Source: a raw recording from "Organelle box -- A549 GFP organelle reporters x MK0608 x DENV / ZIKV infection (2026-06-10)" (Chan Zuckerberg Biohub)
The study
Live human lung adenocarcinoma cells (A549), each well carrying one GFP organelle marker and one mCherry virus reporter, are filmed in 3D with or without dengue (DENV) or Zika (ZIKV) virus, and with MK-0608, an inhibitor of viral genome replication, or its solvent DMSO.

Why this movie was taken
It is one of 16 fields of well D2 (dengue virus plus 30 µM MK-0608); the companion wells are infected with DMSO, uninfected with DMSO and uninfected with MK-0608. It was not chosen for what it shows and may be uneventful. Top left: GFP-TOMM20 (mitochondrial outer membrane), maximum projection that may miss part of the cell depth. Top right: label-free phase, one plane. Bottom left: mCherry pAL40, a DENV infection sensor; from general knowledge, not the record, such sensors are anchored in the endoplasmic reticulum and enter the nucleus once cut by the viral protease. Bottom right: merge, GFP green, mCherry magenta. Spinning-disk confocal, 0.352 µm per pixel. Only 4 frames, at 0, 6, 12 and 18 h after the first; filming began a few hours after virus was added, dose not given. Contrast is fixed, gamma 0.7; bright parts can saturate. Bleaching, drift and focus are uncorrected; cells can move, divide or detach unseen between frames.

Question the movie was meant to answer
With virus and MK-0608 both present, do the sensor's location and brightness, the mitochondria or the cells change over 18 h, and if so in which cells?

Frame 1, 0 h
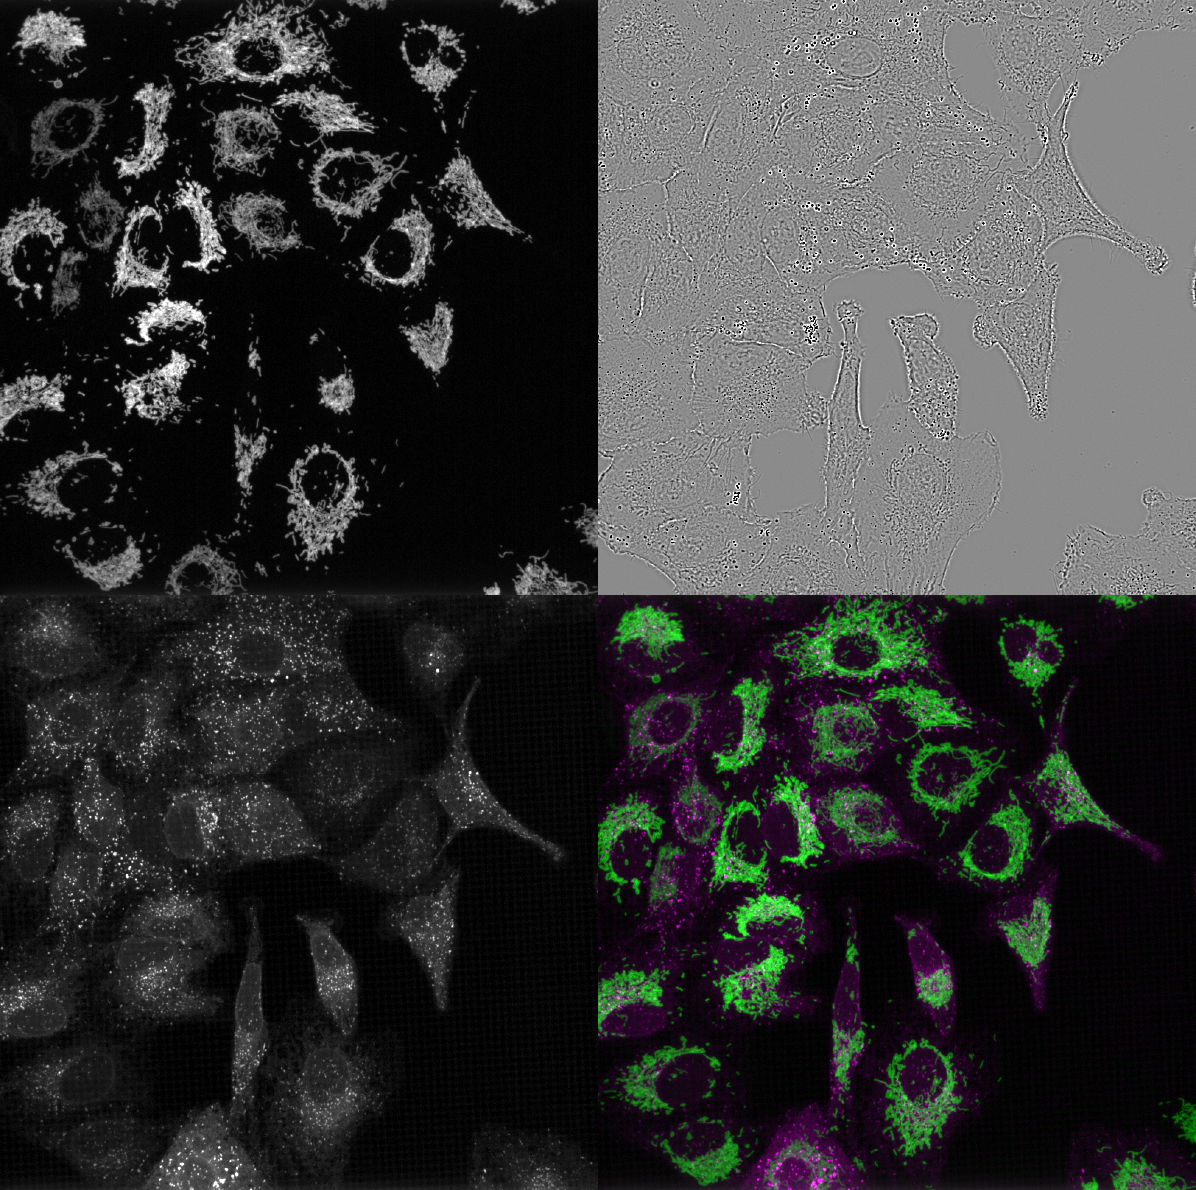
These A549 lung epithelial cells are in the first hours of possible dengue infection, and none yet shows clear evidence of viral protease activity. Dengue normally enters through endosomes, translates its RNA into a polyprotein at the ER, and copies its genome in remodelled ER membranes. The viral protease NS2B-NS3 cuts the polyprotein, and should also cut the ER-anchored pAL40 sensor, freeing mCherry to enter the nucleus. MK-0608, a nucleoside analogue, blocks genome copying, so too little protease should accumulate to move the sensor, although incoming RNA can still be translated.

At this baseline, sensor signal is spread through the cytoplasm with many bright puncta, and no nucleus clearly outshines its cytoplasm. A few nuclei are about as bright as their surroundings, which could be ER above or below them in projection. The puncta are probably mCherry in lysosomes, where it resists degradation, or sensor aggregates. Expression varies between cells, so each is best compared with itself.

TOMM20 outlines long, tubular mitochondria that ring nuclei or gather on one side, without widespread fragmentation. The cells look healthy: they are spread in an incomplete sheet, with elongated, probably motile cells at its open edges.

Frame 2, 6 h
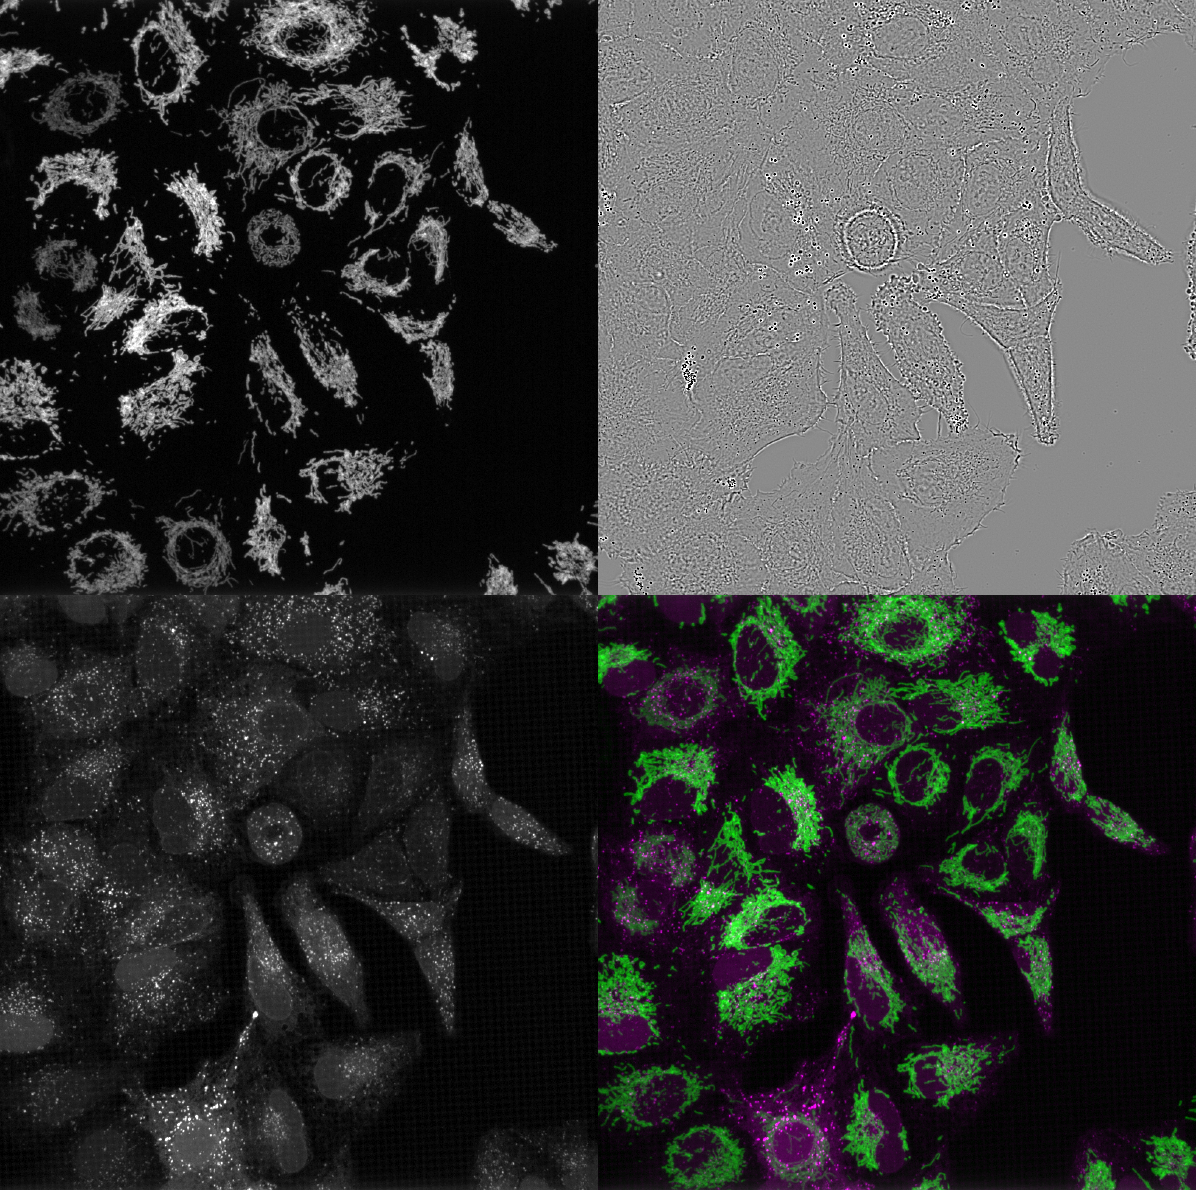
The sensor has begun to move in a subset of cells: about ten of some thirty nuclei now hold smooth mCherry at or above the level of their cytoplasm, including cells at the left edge, in the left-centre cluster and below the gap. The large cell at the top is in transition, its nucleus brighter than at 0 h but only level with its cytoplasm, while many neighbours keep dimmer nuclei. The two uninfected fields compared, with and without MK-0608, show no such filling, so drug effects or spontaneous leakage are unlikely causes. If pAL40 reports as expected, these cells carry some viral protease, perhaps translated from incoming genomes or from replication that MK-0608 has not fully blocked. Infected fields without the drug already hold many more sharply filled nuclei at this time, which fits slower protease build-up here.

Mitochondria remain tubular in these cells, so sensor relocation comes without obvious fragmentation. The population is also still moving and probably dividing: cells have spread into the central gap, one has rounded up with mitochondria packed around a clear centre, probably for mitosis, and two end-to-end pairs at the open edge occupy places where single cells lay, suggesting unseen divisions.

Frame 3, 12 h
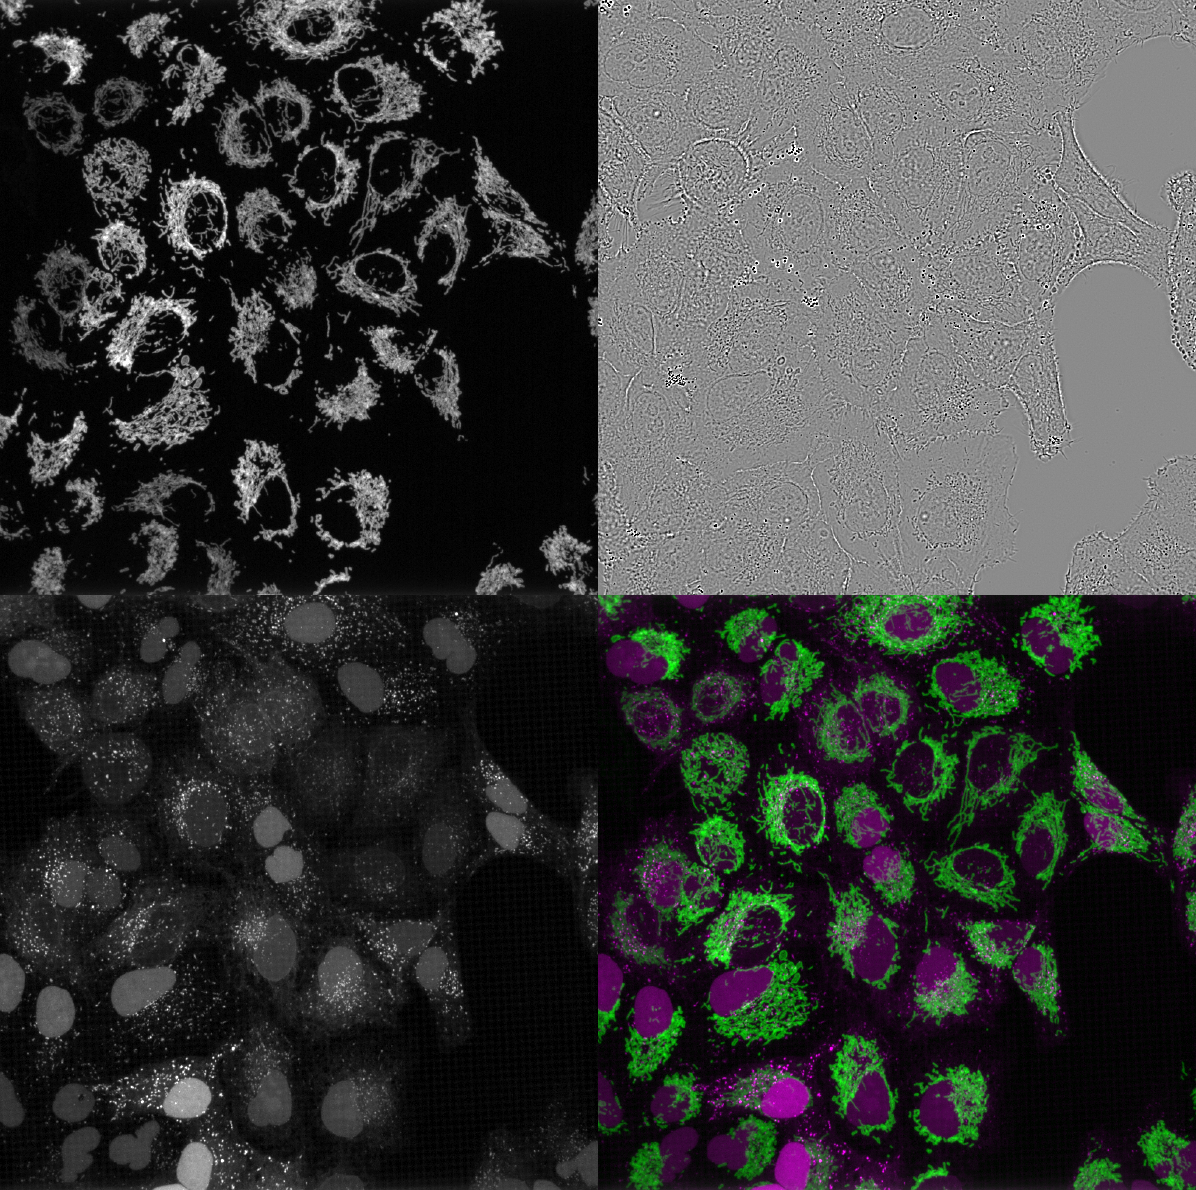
The sensor's move into nuclei has spread and strengthened: about 60% of the cells now hold smooth mCherry in nuclei more than twice as bright as their cytoplasm. The large cell at the top, whose nucleus only matched its cytoplasm at 6 h, has switched, as has the pair at the open edge; two cells at the lower left are brightest. Dim cytoplasm around many bright nuclei suggests relocation of released mCherry rather than simply more expression. Uninfected cells, with or without MK-0608, still keep the sensor out of their nuclei, so the shift goes with the virus. If pAL40 reports faithfully, protease is accumulating despite MK-0608, through translation of incoming RNA or incomplete inhibition. The field now resembles infected cells without drug at about 6 h, so the drug probably delays the response. Several right-centre cells still have dim nuclei, so it is uneven.

The cell rounded at 6 h has probably divided: two small, adjacent cells with bright nuclei occupy its place. Pairs at the upper left and upper centre, both still unswitched, also lie where single cells lay at 6 h. Another cell at the upper left has now rounded, probably for mitosis. Cells have filled the central gap, and mitochondria remain mostly tubular, so switched cells show no clear mitochondrial collapse or death.

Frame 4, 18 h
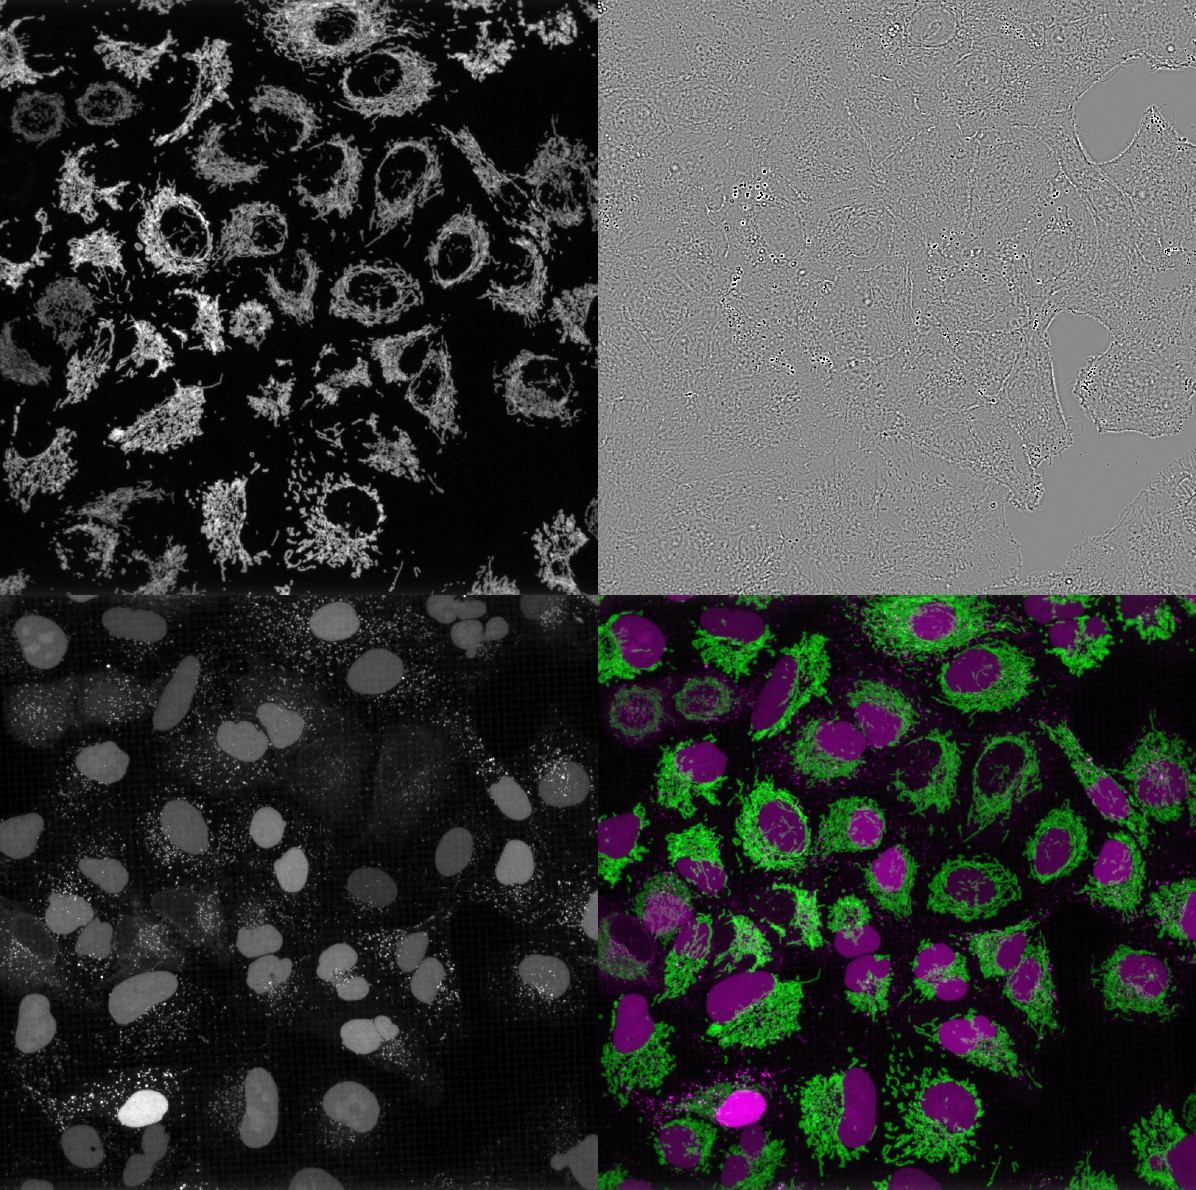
The sensor has now moved into the nucleus in about 85% of cells, and filled nuclei are typically some nine times brighter than their cytoplasm. Paired cells near the upper centre, still hazy at 12 h, now have sharply filled nuclei, and several right-centre nuclei have brightened over a darker cytoplasm. This again suggests release of existing mCherry from the ER. The puncta persist, as expected if they are a lysosomal or aggregated pool. The exceptions matter: two small upper-left cells, one at the left edge and two at left-centre still carry cytoplasmic signal without clear nuclear filling. The left-centre two lie where one unswitched cell lay at 12 h, so they are probably its daughters. Two right-centre cells also stay dark, but express too little sensor to weigh much.

Uninfected cells keep the sensor cytoplasmic throughout, with or without drug, so leakage does not explain the change. If pAL40 is faithful, 30 µM MK-0608 did not prevent protease accumulation here, but it probably slowed it: infected cells without drug reached this level by about 12 h.

Mitochondria stay largely tubular, though one lower cell now has shorter, scattered ones. Some nuclei look lobed or clustered, perhaps from faulty division, overlap or pressure from virus-remodelled ER; at least one was already two-lobed at 6 h. The sheet keeps closing its gaps, without evident widespread death.

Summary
Dengue's RNA is translated at the ER into a polyprotein, which the viral protease NS2B-NS3 helps to cut. That protease should also cut the ER-anchored pAL40 sensor, freeing mCherry to enter the nucleus; a similar reporter began to move about 8 h after dengue infection and did not move in uninfected cells [PMC9640912]. MK-0608 should block genome copying, but not translation of RNA already delivered. At 0 h these A549 cells held mCherry in cytoplasm and puncta, with nuclei typically a little dimmer than cytoplasm. By 6 h about a third of nuclei had begun to fill. By 12 h about 60% were more than twice as bright as their cytoplasm, and by 18 h about 85% were filled, typically ninefold brighter, over a darkened cytoplasm that fits relocation of existing sensor. A few cells stayed unswitched. Because freed mCherry can accumulate, low protease activity might produce this over hours, so nuclear filling does not by itself show ongoing genome copying. Mitochondria remained mainly tubular. The sheet kept closing its gaps, and cells apparently divided: one rounded at 6 h, and two adjacent cells held its place at 12 h. Widespread death was not evident.

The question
Largely answered for the sensor. With virus and MK-0608 present, it clearly changed location: in a minority of cells at 6 h, most at 12 h, and nearly all well-expressing cells at 18 h. Exceptions at 18 h are two upper-left cells, one at the left edge, two at left-centre, and two weak expressers at right-centre. Typical nuclear brightness rose almost fourfold, most of all in a lower-left cell that is near but mostly below the display ceiling at 18 h. Mean sensor signal across the field rose only about 40%, much as in uninfected cells with the drug, so relocation dominates. Mitochondria changed little, except for shorter, scattered ones in one lower cell at 18 h. One uninfected field with DMSO and one with MK-0608 showed no nuclear filling over 18 h, so the shift goes with the virus. Two infected fields with DMSO filled earlier, with roughly 20 sharply filled nuclei at 6 h and nearly 40 at 12 h; this field and another of its well reached similar counts about 6 h later. MK-0608 therefore probably delayed the response without preventing it. Half-maximal inhibition of flaviviruses in other cells takes 5 to 15 µM [PMC4862633], so incomplete inhibition at 30 µM is plausible. Only one well per condition was compared, so a difference in virus dose or cell density could contribute.

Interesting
1. Neighbouring, probably sister, cells often share sensor state. The upper-centre pair was hazy at 12 h and filled at 18 h, while the upper-left pair, and a left-centre pair that replaced one unswitched cell after 12 h, stayed unfilled. Daughters may inherit similar viral RNA, protease or sensor levels. Confidence is moderate for the pattern and for kinship. Imaging every 10 minutes with lineage tracking, then staining viral RNA, would test this.

2. Several nuclei looked lobed, clustered or accompanied by small bodies at 12 and 18 h, and one was already two-lobed at 6 h. Irregular outlines were commoner in infected fields without drug at 18 h (about 40 to 45% of filled nuclei, against about 20% with it), although touching nuclei inflate both. Zika's remodelled ER presses nuclei into bean shapes, and dengue builds similar compartments [PMC8699624], so virus-driven deformation limited by MK-0608 is possible beside mitotic errors or overlap. Confidence is low to moderate. DNA, lamin and ER staining, scored across all four conditions, would test this.

3. Mitochondrial networks stayed tubular after the sensor switched, as in the large top cell at 12 and 18 h. They also stayed largely tubular in infected cells without drug, where the sensor switched earlier, so protection by MK-0608 is not needed to explain it; protease activity may simply be too low, or too recent, to remodel mitochondria. Confidence is moderate for the observation and low for the cause. Measuring network shape against time since switching, in drug and DMSO wells, would test this.

